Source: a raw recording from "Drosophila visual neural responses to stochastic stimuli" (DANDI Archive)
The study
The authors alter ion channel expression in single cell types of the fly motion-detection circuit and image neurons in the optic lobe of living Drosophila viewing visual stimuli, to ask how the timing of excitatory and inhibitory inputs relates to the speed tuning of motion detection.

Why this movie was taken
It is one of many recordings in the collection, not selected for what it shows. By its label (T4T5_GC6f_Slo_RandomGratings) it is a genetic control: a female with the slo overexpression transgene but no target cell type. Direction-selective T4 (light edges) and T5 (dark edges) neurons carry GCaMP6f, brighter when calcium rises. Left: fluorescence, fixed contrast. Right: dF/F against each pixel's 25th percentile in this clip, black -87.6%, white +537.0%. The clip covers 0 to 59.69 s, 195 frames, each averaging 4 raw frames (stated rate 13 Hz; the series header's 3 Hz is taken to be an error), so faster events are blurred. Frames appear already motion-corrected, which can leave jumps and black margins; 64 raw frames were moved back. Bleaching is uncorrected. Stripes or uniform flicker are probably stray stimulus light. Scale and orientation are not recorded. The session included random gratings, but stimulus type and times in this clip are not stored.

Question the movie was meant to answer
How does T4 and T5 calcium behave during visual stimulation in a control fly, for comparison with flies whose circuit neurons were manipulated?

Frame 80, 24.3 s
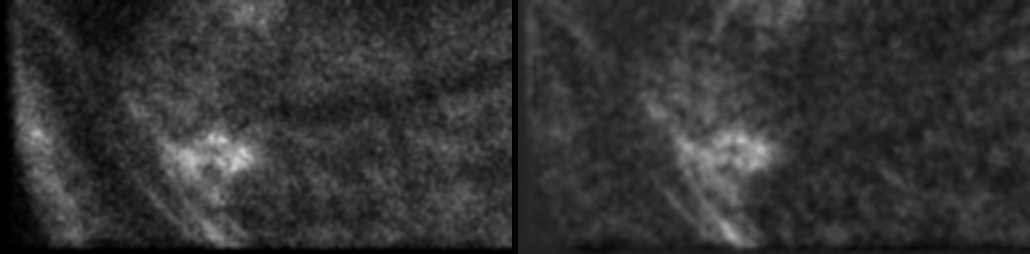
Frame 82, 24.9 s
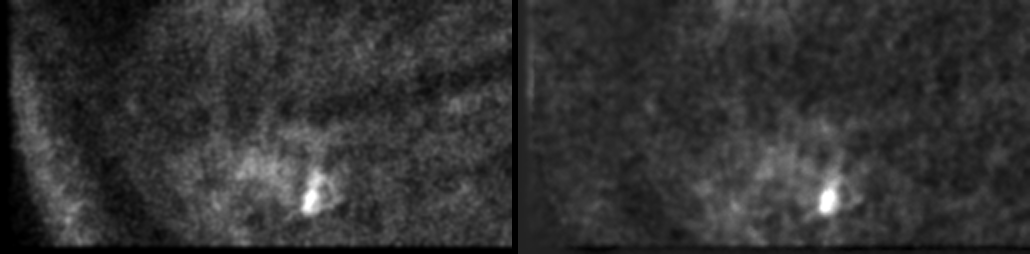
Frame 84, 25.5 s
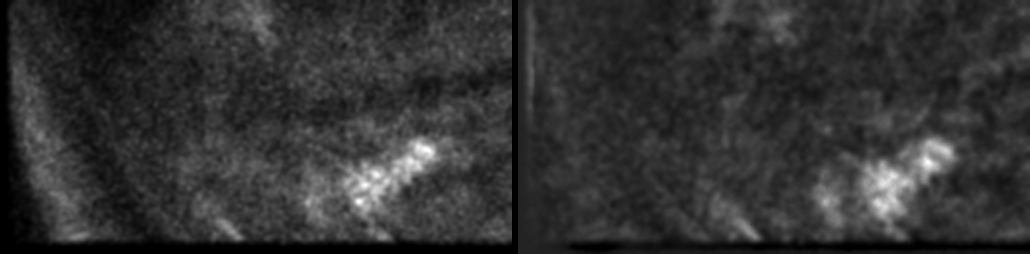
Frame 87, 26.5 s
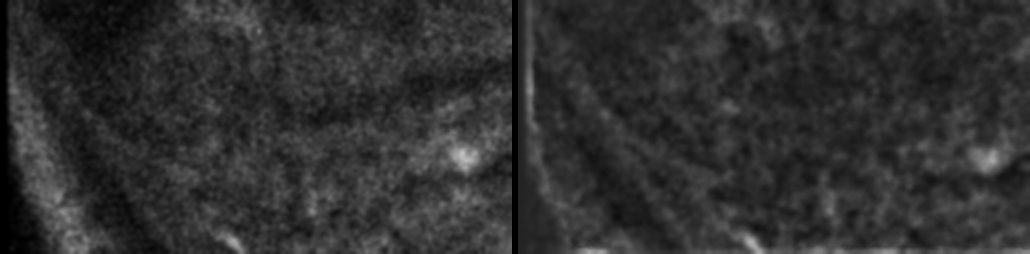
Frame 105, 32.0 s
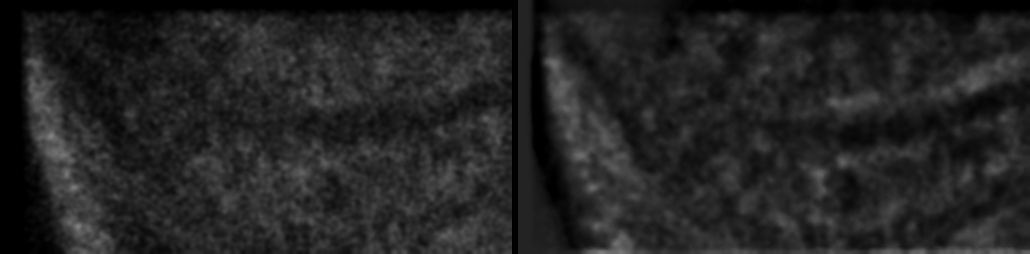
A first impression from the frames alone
Slow dendritic calcium with silent terminals. Seen: after the second wave the strip brightens slowly from 26.8 s to nearly 1.8 times rest at 28.3 to 28.9 s and returns near rest by 31.1 s. No zone travels along it, and the terminals in view stay quiet while the tissue keeps its position. This differs in speed and form from the strip's response to the first and third waves. Inference: dendrites may receive input too weak, or in the wrong direction, to raise terminal calcium; or their axons may end outside the plane. If the first is true, it would show a threshold between dendritic input and output.

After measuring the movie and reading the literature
Slow strip glow, one weak output patch
A slow calcium rise in a band of fly motion-detecting nerve processes is real, and while most output endings in view stay quiet one small patch brightens with it, so this single-plane clip cannot show that the outputs were blocked.

What is missing comes first: the stimulus log, other imaging planes and any matching of dendrites to their own terminals. Cause and mechanism are therefore untested.

The movie shows a layered neuropil, probably the lobula plate where T4 and T5 axons end, and a curved strip across a gap, probably a dendritic layer. The first reader saw the strip brighten slowly while terminals stayed silent, and suggested a threshold between dendritic input and output.

The brightening is real. The strip reaches about 1.6 times quiet at 28.3-28.9 s and is near rest by 31.1 s. It lasts 2-4 s, against under 1 s for the waves at 12 and 34 s. The tissue matches its quiet template at the peak (correlation 0.90 or more), but not during onset. Other movements did not brighten the strip, and averaging four raw frames cannot create so long a rise. The rise is not uniform: the upper strip follows the foot by roughly half a second to a second, in the sense of the 34 s wave.

The terminals are mostly, not wholly, quiet. Of 175 terminal tiles that respond in the two waves, 4 join the slow event. The median tile-to-strip ratio falls from about 0.5 in the waves to zero. This counts for the first reader and against my earlier view that terminal gain was ordinary. The 4 tiles form one patch that dips after the second wave and rises again to +0.44 at the strip's peak. It was chosen after the fact, but 18 of 23 sham windows give no active tile, and the others fall in movement or the tail of the first wave. The fibres leaving the strip's foot also brighten.

A rise at this time appears in 2 of the 4 other movies with a strip: clearly in rec_15982438, weakly in rec_15983393. In rec_15982438 a terminal patch rises with the strip (r 0.89) while the remaining neuropil does not (r 0.01). Waves near 12 and 34 s recur at the same times, so the opening stimulus appears shared.

The simplest account follows from known anatomy. One dendritic layer holds all four direction subtypes, while their terminals separate into four layers (PMC5582866). Motion that suits few of the terminals in this plane would light the strip and leave most terminals quiet. A threshold in some subtypes would look the same here. The source paper could not be opened. What remains new is one example, not a mechanism.

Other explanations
(1) Attenuation or a threshold between dendrite and terminal, about 12%. For: 171 of 175 wave-responsive tiles quiet, median ratio -0.02 against 0.53 and 0.45. Against: one patch does rise, and a sister fly shows strip and terminals together. The patch-to-strip peak ratio of 0.73, between 2.0 and 0.50 in the two waves, is weak evidence because the patch was selected. 
(2) Matching terminals out of plane: likely part of the best explanation; not testable in one plane. 
(3) Depth or motion artefact: about 5% for the peak, about 25% for the onset shape and part of the drift. 
(4) Patch is afterglow of the second wave or unrelated to the strip: about 20%. Against afterglow: dip, then second rise. Unrelated cells are not excluded. 
(5) Spontaneous or behaviour-linked activity, about 15%. For: absent in 2 of 4 movies, movement just before. Against: same clock time in rec_15982438 and weakly in rec_15983393. 
(6) Stray light, under 3%: dark corner flat.

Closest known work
Nearest opened: PMC5582866 (passages). Same cells; places T4 dendrites in one medulla layer, T5 dendrites in one lobula layer, and terminals in four lobula plate layers by direction. Recordings described are from the lobula plate; no dendrite-with-terminal calcium comparison in the passages read. Left as new: only this one example of strip and terminals in the same plane. 
PMC13211874 (opened, passages): GCaMP6f in T4/T5 terminals with moving edges in several directions and flashes; terminals only. 
PMC5047565 (opened, passages): direction-specific lobula plate layers, diagonal motion; strip not measured. 
PMC7069908 (opened, passages): review of direction selectivity on T4/T5 dendrites and layered terminals. 
PMC8891015 (not opened; abstract only): multiplication-like integration on T4 dendrites.

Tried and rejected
My first reading, that terminal gain was ordinary, rested on one selected patch; the all-tile count (4 of 175) went against it and it was withdrawn. Depth or motion cause: rejected for the peak, not for the onset. No travel: replaced by a modest drift. Tile correlation with wave 3 returned NaN from shifted margins and was not used. Ranking tiles by correlation alone was uninformative (median r 0.45). In rec_15982438 the 31-33.4 s window was set aside because the strip also follows the remaining neuropil (r 0.97). Sham windows are not all clean: frames 49-53 give 10 tiles, in the tail of the first wave. Projection: each frame averages 4 raw frames (0.31 s), which blurs fast events but cannot make a 2-4 s rise; the 8-bit fixed contrast and 1 px smoothing do not produce it either. The 60 s excerpt limits the count to one event, and raw frames moved back in registration may affect the onset.

